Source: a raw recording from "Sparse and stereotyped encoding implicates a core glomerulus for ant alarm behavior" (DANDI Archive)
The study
The authors image odour-evoked calcium signals in the antennal lobe, the brain's first smell centre, of living clonal raider ants (Ooceraea biroi). They ask how alarm pheromones are represented across glomeruli and how alike this is between individuals.

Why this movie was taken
It is one of many recordings, in the unilateral alarm pheromone set, made to compare pheromones, general odorants and a paraffin oil control across ants; it was not chosen for what it shows. A worker 97-104 days into adulthood expresses GCaMP6s in olfactory sensory neurons (ObirOrco-QF2, 15xQUAS-GCaMP6s; also ie1-DsRed); their axons brighten as calcium rises. The alarm pheromone 4-methyl-3-heptanone (48%) was given from 2.3 to 7.3 s. Right antennal lobe, two-photon; up is lateral, right anterior (the picture may be rotated or mirrored). Left: fluorescence, dim planes brightened. Right: largest dF/F among planes against the first two volumes, black 0% or less to white +221%; falls are not shown. Maximum projection of 8 of 33 planes (35-140 µm deep), so depth is lost. 40 volumes, about 1.2 s apart, 0-47.18 s; 0.385 µm per pixel. Sideways shifts were corrected; movement or depth drift can still cause speckle, patches or bright edges at right. Bleaching is uncorrected.

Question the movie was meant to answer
Does fluorescence in the antennal lobe change around the odour pulse, and if so where, when and for how long?

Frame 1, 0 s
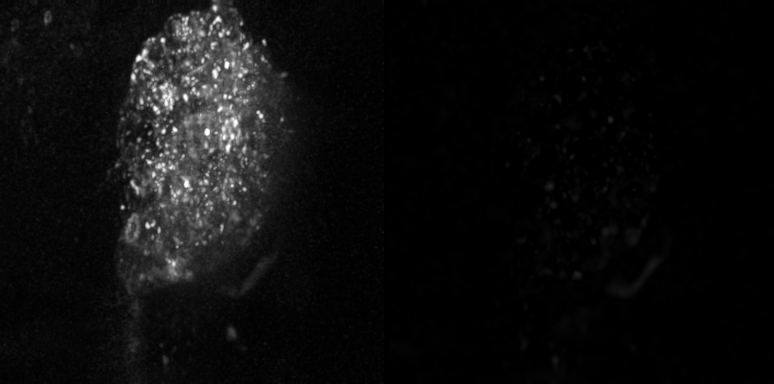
The antennal lobe is at rest before the odour, and its GCaMP6s signal shows sensory axons filling a compact neuropil. Olfactory sensory neurons in the antenna carry odorant receptors that work with the co-receptor Orco, and their axons end in glomeruli, where they synapse onto projection neurons and local interneurons. In insects generally, neurons sharing a receptor converge on the same glomerulus, and clonal raider ants have roughly 500 of them. When an odorant opens the receptor channels, spikes reach the terminals, voltage-gated calcium channels open and GCaMP6s brightens, so this signal reports the input to the lobe and not its output.

The pulse of 4-methyl-3-heptanone will test whether an alarm signal recruits many glomeruli or only a few.

The resting lobe is densely speckled, with small bright spots over a fainter meshwork. These are probably indicator-rich axon swellings or bundles, perhaps with some autofluorescent granules, and their brightness alone does not mean they are active. Glomerular borders are hard to separate because depths are merged. The change map is almost empty, with faint specks and a weak curved band at the anteromedial margin. This volume helps define the baseline, so that emptiness sets the reference and does not prove the neurons are silent; spontaneous firing may be included in it.

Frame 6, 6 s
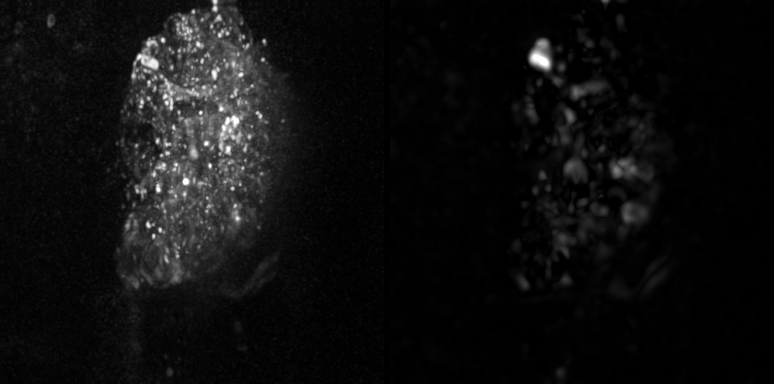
Olfactory sensory axons serving one compact spot at the posterolateral edge of the lobe are now strongly active, probably because 4-methyl-3-heptanone is opening their receptors and calcium is entering their terminals. The spot is about 10 by 8 µm, as expected of one glomerulus, or perhaps two touching ones. It is absent just over a second into the pulse, clear by 5 s and stronger at 6 s, when its core reaches the top of the dF/F scale. The lag probably includes odour travel to the antenna, and the continued rise fits calcium building up during sustained firing, plus GCaMP6s's slow kinetics.

Weaker patches also appear centrally and anteriorly at 6 s. Some may be less sensitive glomeruli beginning to respond, but the resting speckle has changed too, suggesting a depth shift, and faint patches had already flickered around 2 s. A curved fibre running from the posterolateral spot into the lobe comes into view in the same volume, perhaps its axon bundle. So far, the convincing input is very local. The anteromedial band comes and goes before the odour, so it is probably movement.

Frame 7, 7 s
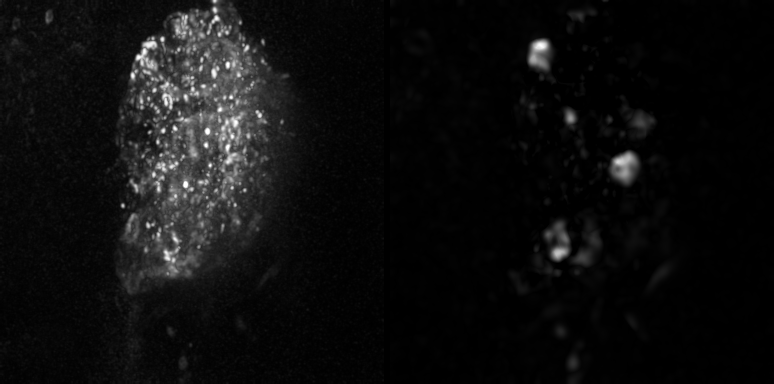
Sensory axons now appear to be driving a few separate glomeruli, not just one, as the pulse reaches its end. An anterior patch that was weak and broken at 6 s has become a compact, glomerulus-sized spot with strong dF/F, and a second, uneven one has appeared near the medial side, with a brighter core on its medial edge. A weaker patch of similar size has also appeared anterolaterally, probably a fourth input. The later appearance of these sites could reflect receptors less sensitive to 4-methyl-3-heptanone, but depth movement could also have hidden or exposed them.

That movement matters: the lobe's speckle has changed again and most of the scattered change seen at 6 s has gone, including a central patch and a rounded anteromedial one, so those were probably not sustained input. One small spot deep within the lobe, present since 5 s, remains and is brighter, but it is too small to be read as a whole glomerulus. In the posterolateral glomerulus the lateral part brightens while the medial part dims, which fits the same shift better than adaptation. My earlier reading of input at a single spot was too narrow; still, most of the lobe shows no clear rise.

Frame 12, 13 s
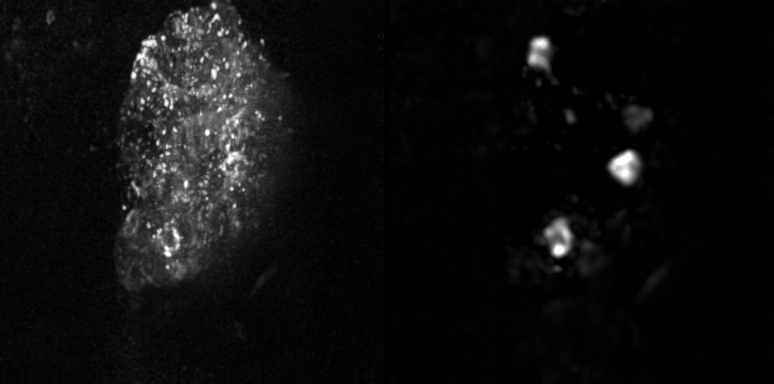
The sensory axons keep calcium high in the same few glomeruli for almost 6 s after the pulse ends, so the response outlasts the odour command. The anterior glomerulus even strengthens after odour-off, with some dips, from about 60% at the end of the pulse to about 100% dF/F, and its axons now stand out in the fluorescence itself. GCaMP6s's slow decay alone would give a fall, so the neurons probably keep firing, perhaps because ketone lingers around the antenna or at the receptors; depth drift could add to the rise.

The medial glomerulus also remains active, but its shape and strength fluctuate between volumes, as expected if it moves through the imaged planes. Its hollow, ring-like signal suggests that axon terminals are concentrated around the rim. The weaker, glomerulus-sized anterolateral patch persists throughout at about 30%, which makes it a convincing fourth, modestly driven input.

The posterolateral glomerulus stays strongly active, with no sign of adaptation. The small central spot that rose with the pulse is fading. Most of the lobe still shows no sustained rise.

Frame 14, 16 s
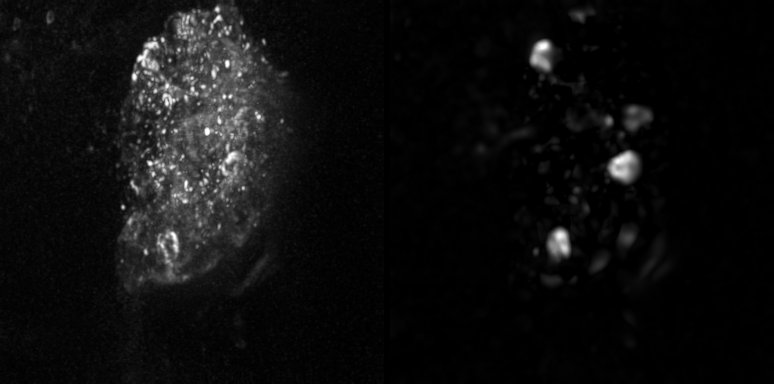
The sensory axons are still holding calcium high in the same four glomeruli almost 9 s after the pulse ended, with no clear new recruitment. The posterolateral, anterior and medial glomeruli remain strong and the anterolateral one stays weaker but steady, so their ranking holds while the response barely declines. That plateau probably reflects continued firing, from ketone lingering at the antenna or receptors that shut off slowly, since GCaMP6s decay alone should have dimmed them more.

The medial glomerulus has lost its very bright medial core and become more compact, probably because it shifted in depth. Its axons form a ring in the fluorescence, but the fractional rise now largely fills the interior, so the ring is better read as how axons are distributed than as rim-only activity.

Faint patches along the anteromedial margin appear as the lobe's edge changes, so they are probably movement. A weak central patch lasts two volumes and remains uncertain.

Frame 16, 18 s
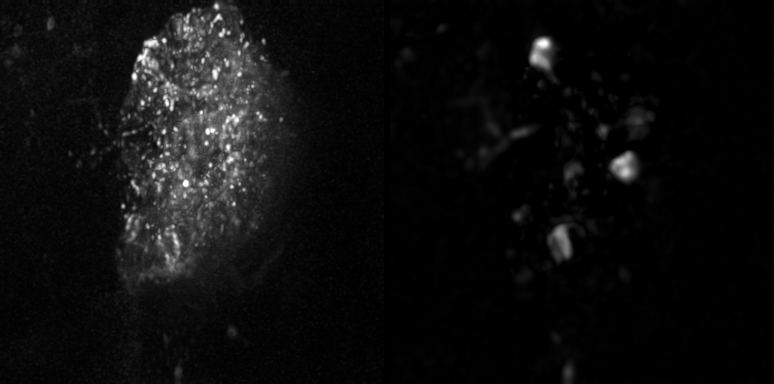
The sensory axons still hold calcium above baseline in the posterolateral, anterior and medial glomeruli nearly 11 s after the pulse ended, so their input has far outlasted the odour command. At 17 s the response was essentially unchanged. By 18 s three of them have dropped together in a single volume: the anterior glomerulus by more than a third, the medial and anterolateral ones by about half. The posterolateral one instead brightens.

This could be the start of calcium clearance as firing wanes, but a depth shift is at least as likely, because the drop is abrupt and not shared by the posterolateral glomerulus. In the same volume, the medial ring of axons breaks up, the anterior glomerulus's axons stop standing out, and branched, fibre-like structures sharpen beyond the lobe's posterior edge, where they were faint from about 15 s. Those fibres probably moved into view rather than becoming active.

The anteromedial patches vanished by 17 s and the central patch did not persist, which supports reading them as movement. A faint posteromedial patch spans two volumes but is too weak to count as new input.

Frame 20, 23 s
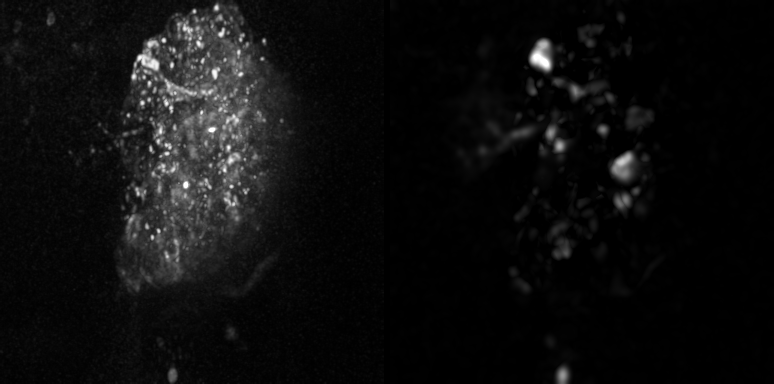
The sensory axons still hold calcium high in the posterolateral glomerulus almost 16 s after the pulse ended. The anterior glomerulus also remains active but has not recovered from its drop at 18 s: it has settled at roughly half its 17 s level, and the anterolateral one is likewise halved. The posterolateral glomerulus varies between volumes but stays near the top of the dF/F scale, and its axons stand out in the fluorescence by 23 s. Input this prolonged again suggests continued firing, probably from lingering ketone or slow receptor shut-off, though it may now be weakening in some glomeruli.

The medial glomerulus is compact at 19 and 22 s but breaks into fragments at 21 and 23 s. A spot medial to the lobe brightens in the same broken-up volumes, so tissue movement probably explains the fragmentation better than firing switching on and off. Some loss of medial input could still be hidden.

The curved fibre running from the posterolateral glomerulus into the lobe becomes clearer, and the medial part of that glomerulus is brightest in the same volumes, so both are probably moving into view. The small new spots near the centre and medial to the anterior glomerulus appear as the speckle shifts, so they are not convincing recruitment.

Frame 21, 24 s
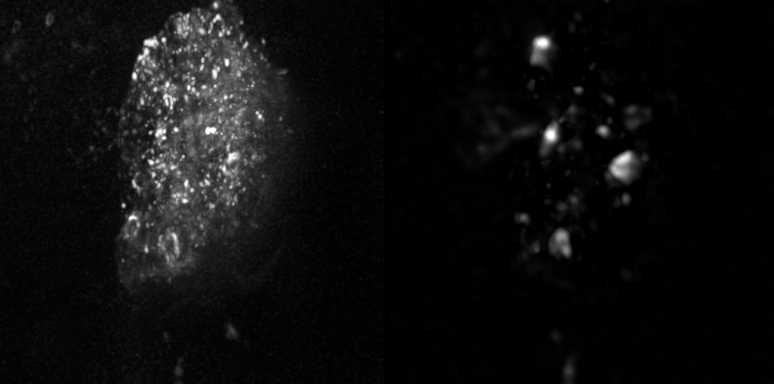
The sensory axons are still driving the posterolateral, anterior and medial glomeruli about 17 s after the pulse ended. The medial glomerulus, in fragments at 23 s, is compact again and its ring of axons has returned in the fluorescence. Recovery within one volume supports reading the fragmentation as movement: calcium there had probably stayed raised while the glomerulus lay partly outside the matching depth. The anterior glomerulus brightens by about a third in the same volume, so part of its lower signal since 18 s was probably movement too. Even so, the anterior, medial and anterolateral glomeruli all remain below their 17 s levels, so some waning of input is possible.

The posterolateral glomerulus keeps a very bright lateral core while its medial part dims. The curved fibre beside it vanishes in the same volume, so the tissue probably shifted in depth, although uneven loss of calcium within the glomerulus cannot be excluded.

A posterior-central spot becomes much brighter where two smaller ones lay at 23 s. Bright resting speckle lies there, so displacement explains it better than late recruitment.

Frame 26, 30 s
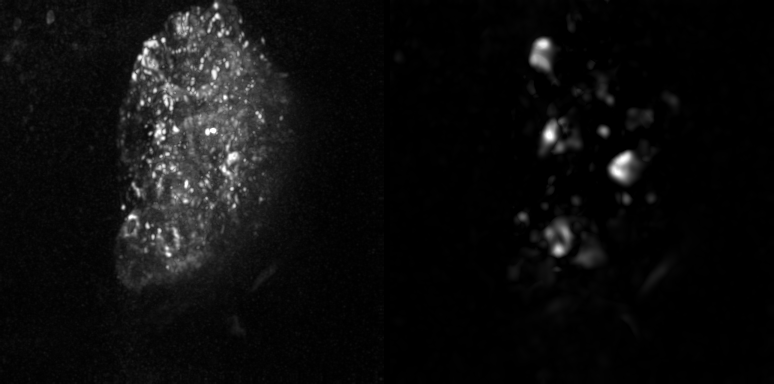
The sensory axons still hold calcium high in the posterolateral, anterior and medial glomeruli about 23 s after the pulse ended. The anterior glomerulus climbs a little, from about 50% at 25 s to about 70% at 30 s, while the anterolateral one stays weak, so input is probably still being maintained by lingering ketone or slow receptor shut-off.

The posterolateral glomerulus keeps its bright lateral core until 29 s, then its medial part brightens again at 30 s. In that volume the medial glomerulus becomes ring-like, its axons break up, and fibres appear beyond the lobe. A depth shift therefore explains these changes, and the fainter patch beside the medial glomerulus, better than new firing.

The posterior-central spot persists in every volume and survives the 30 s shift. In the fluorescence it is a cluster of separate bright puncta that was not there at rest, not a diffusely brightened glomerulus. Lasting displacement of axon swellings or granules therefore remains the likelier reading, although a late or previously hidden input is possible. Other central patches flicker without lasting.

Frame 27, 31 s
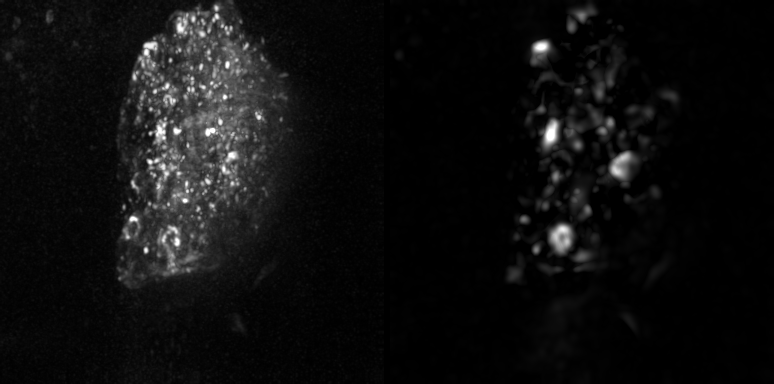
The sensory axons still hold calcium high in the posterolateral, anterior and medial glomeruli about 24 s after the pulse ended. The medial glomerulus has become a fuller, brighter ring, matching the ring of axons that has re-formed in the fluorescence. The anterior one dims a little, and the posterolateral one again keeps only its lateral core bright.

Many small, weak spots and wisps appear through the lobe within one volume, but they probably do not mean a late wave of recruitment. The resting speckle is rearranged throughout, and thin bands outline the lobe's medial and lateral edges, as expected from a depth shift. That shift can also explain the uneven posterolateral signal, so neither clearance nor renewed firing is needed.

The posterior-central spot stays compact and brightens in this same volume, together with other punctate sites across the lobe. Brightening in step with a lobe-wide shift points to displaced axon swellings rather than stronger input. The anterolateral glomerulus is faint and hard to separate from the scatter.

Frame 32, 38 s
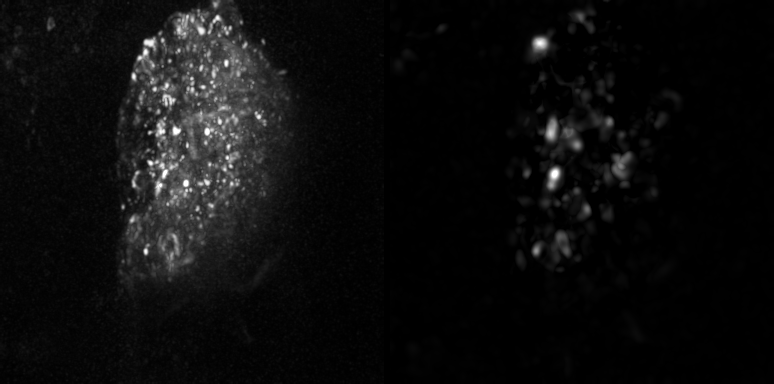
The sensory axons appear to be losing calcium in the anterior glomerulus, which dims over several volumes, from nearly 60% at 31 s to about 30% at 38 s, and by 35 s has broken into weak fragments. The weaker anterolateral glomerulus sinks almost to nothing by 38 s. The medial glomerulus does not fade alongside them: its ring stays bright through 36 s, so this looks more like firing waning at some inputs than a lobe-wide shut-off. A slow depth drift could still contribute.

The medial collapse at 38 s is different. It happens within one volume, just as the ring of axons blurs in the fluorescence and the resting speckle is rearranged, so movement explains it better than sudden clearance. The posterolateral glomerulus survives this shift with a bright lateral core, so its axons probably still hold calcium high about 30 s after the pulse.

The posterior-central spot is steady until 36 s, then dims sharply while a spot medial to it flares over bright speckle. That exchange fits displaced axon swellings better than late input.

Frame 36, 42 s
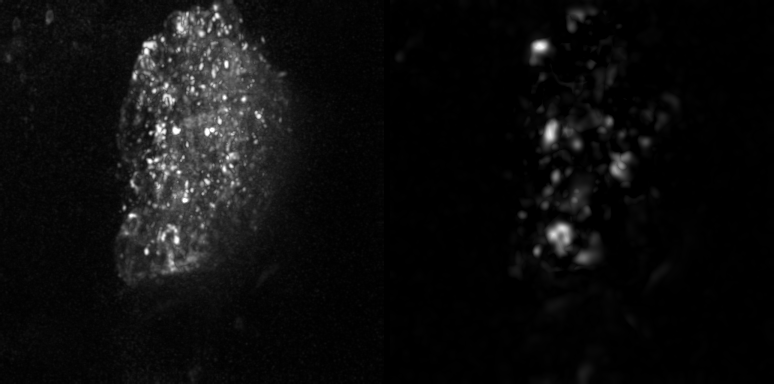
The sensory axons still hold calcium high in the posterolateral and medial glomeruli nearly 35 s after the pulse ended. The medial glomerulus regains its ring at 39 s, distorts at 40 s, nearly vanishes at 41 s and returns as bright as before at 42 s. Its axon ring in the fluorescence blurs at 41 s and sharpens again with it, so these are movements through depth, confirming that the collapse at 38 s was not calcium clearance.

The posterior-central spot dims and recovers with the medial ring, while the spot medial to it flares at 38 and 41 s. This opposite cycling points to two tissue positions that exchange one set of bright puncta for another, which again favours displacement over late input.

The anterior glomerulus stays patchy, at about a third of its peak, and falls little further, so its input has probably waned without ending. The anterolateral glomerulus is too faint to judge.

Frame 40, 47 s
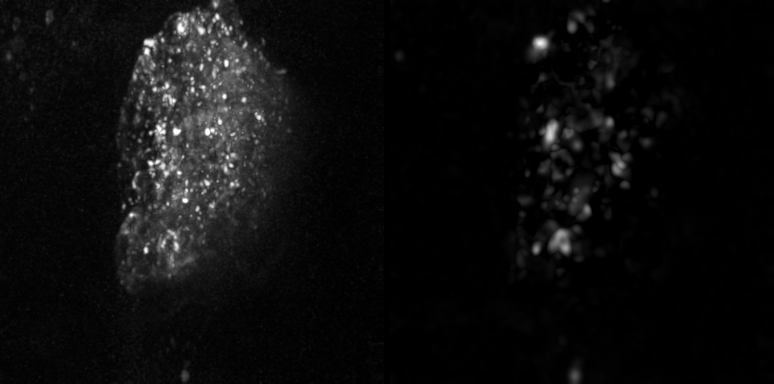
The sensory axons still hold calcium high in the lateral core of the posterolateral glomerulus almost 40 s after the pulse, at about 80% dF/F, so its response has not returned to baseline when the recording ends. This core stays compact and bright in every volume, making it the most dependable input. The glomerulus's medial part is now almost dark, so the active area is less than half of what it was at 13 s; that loss probably owes much to depth drift, though calcium may also have cleared there. Lingering ketone or slow receptor shut-off remain the likeliest causes of the persistence.

The medial glomerulus dims at 44 s, recovers at 45 s, dims again at 46 s and partly recovers by 47 s. The reversals are probably depth movement, but neither recovery reaches the 42 s brightness, so its axons may also be slowly clearing calcium. The patch beside it fades by 46 s, while the anterior glomerulus, at about a quarter of its peak, stays weak and fragmented, consistent with waned input.

The posterior-central spot stays bright while the medial ring fluctuates, so the two sites do not always move together. It remains a cluster of puncta within a lobe whose speckle has settled into a new arrangement, so displacement is still the better reading. The central scatter lies over resting speckle and does not establish broad recruitment.

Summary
Olfactory sensory neurons carry odour information from the antenna into glomeruli of the antennal lobe. When their receptors respond, spikes let calcium into the axon terminals and GCaMP6s brightens, so this movie reports input to the lobe. At 0 s that input showed no marked change. During the 4-methyl-3-heptanone pulse (2.3-7.3 s), axons in a posterolateral glomerulus responded first, clearly by 5 s. Anterior, medial and weaker anterolateral glomeruli were clear by 7-8 s. Most of the lobe never showed a convincing rise, as expected if few receptor types detect this ketone strongly; in other clonal raider ants too, it activates only a few of about 500 glomeruli (PMC11265976). Calcium then stayed high long after the pulse, probably through lingering odour or slow receptor shut-off. The anterior and anterolateral glomeruli dropped by a third to a half at 18 s, partly through movement. The anterior one recovered somewhat by 30 s and then waned to about 30% dF/F by 38 s, while the anterolateral one faded almost to nothing. The medial one, repeatedly interrupted by depth movement, was still bright at 42 s and weaker by 47 s. The lateral core of the posterolateral one remained raised when recording ended.

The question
Yes: fluorescence rises in about four glomerulus-sized sites, three of them strongly. The posterolateral rise is clear at 5-6 s and the full pattern by 7-8 s, against a nearly empty map at 0 s. The posterolateral core is still at about 80% at 47 s, almost 40 s after odour-off, though the glomerulus's medial part has dimmed. The anterior one has largely waned by 38 s, and the medial one persists at least to 42 s. Where and when it starts are answered well, and the same four sites respond in two other trials on this ant, at 48% and 3%. How long it lasts is answered only partly. Depth movement disrupts the medial signal (23, 38, 41 s) and scatters false patches (31, 47 s), falls are hidden, and the recording ends early. Without the paraffin oil control, this movie alone cannot prove odour specificity.

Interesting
1. Input to the posterolateral glomerulus outlasts input to the anterior one. At 3% the same ant shows the same ranking, but the anterior response is gone by about 27 s and the posterolateral core has halved by the end, so duration probably grows with dose. Their receptors may differ in affinity or shut-off, or presynaptic inhibition may differ. I am fairly sure of both persistence and the difference, less so of its exact timing because of drift. Measure odour clearance with a photoionisation detector, vary dose and pulse length, and record longer with volumetric registration.

2. Axons in the medial glomerulus form a ring (13, 31 s), although the fractional rise sometimes fills it. Terminals may concentrate at the rim, leaving the core to other neurites. The ring recurs, so I am fairly sure it is real, but not of its cause. Reconstruct single planes and co-stain axons, synapses and projection neurons.

3. A posterior-central spot brightens between 22 and 24 s and lasts to 47 s, long after odour-off. It is probably displaced puncta: it grows in step with the slow rearrangement of the lobe's speckle, returns in a second 48% trial as that lobe drifts, and is absent from the steadier 3% trial. Late or disinhibited input that needs the high dose is not excluded. Repeat trials with paraffin oil and a calcium-insensitive reference label.

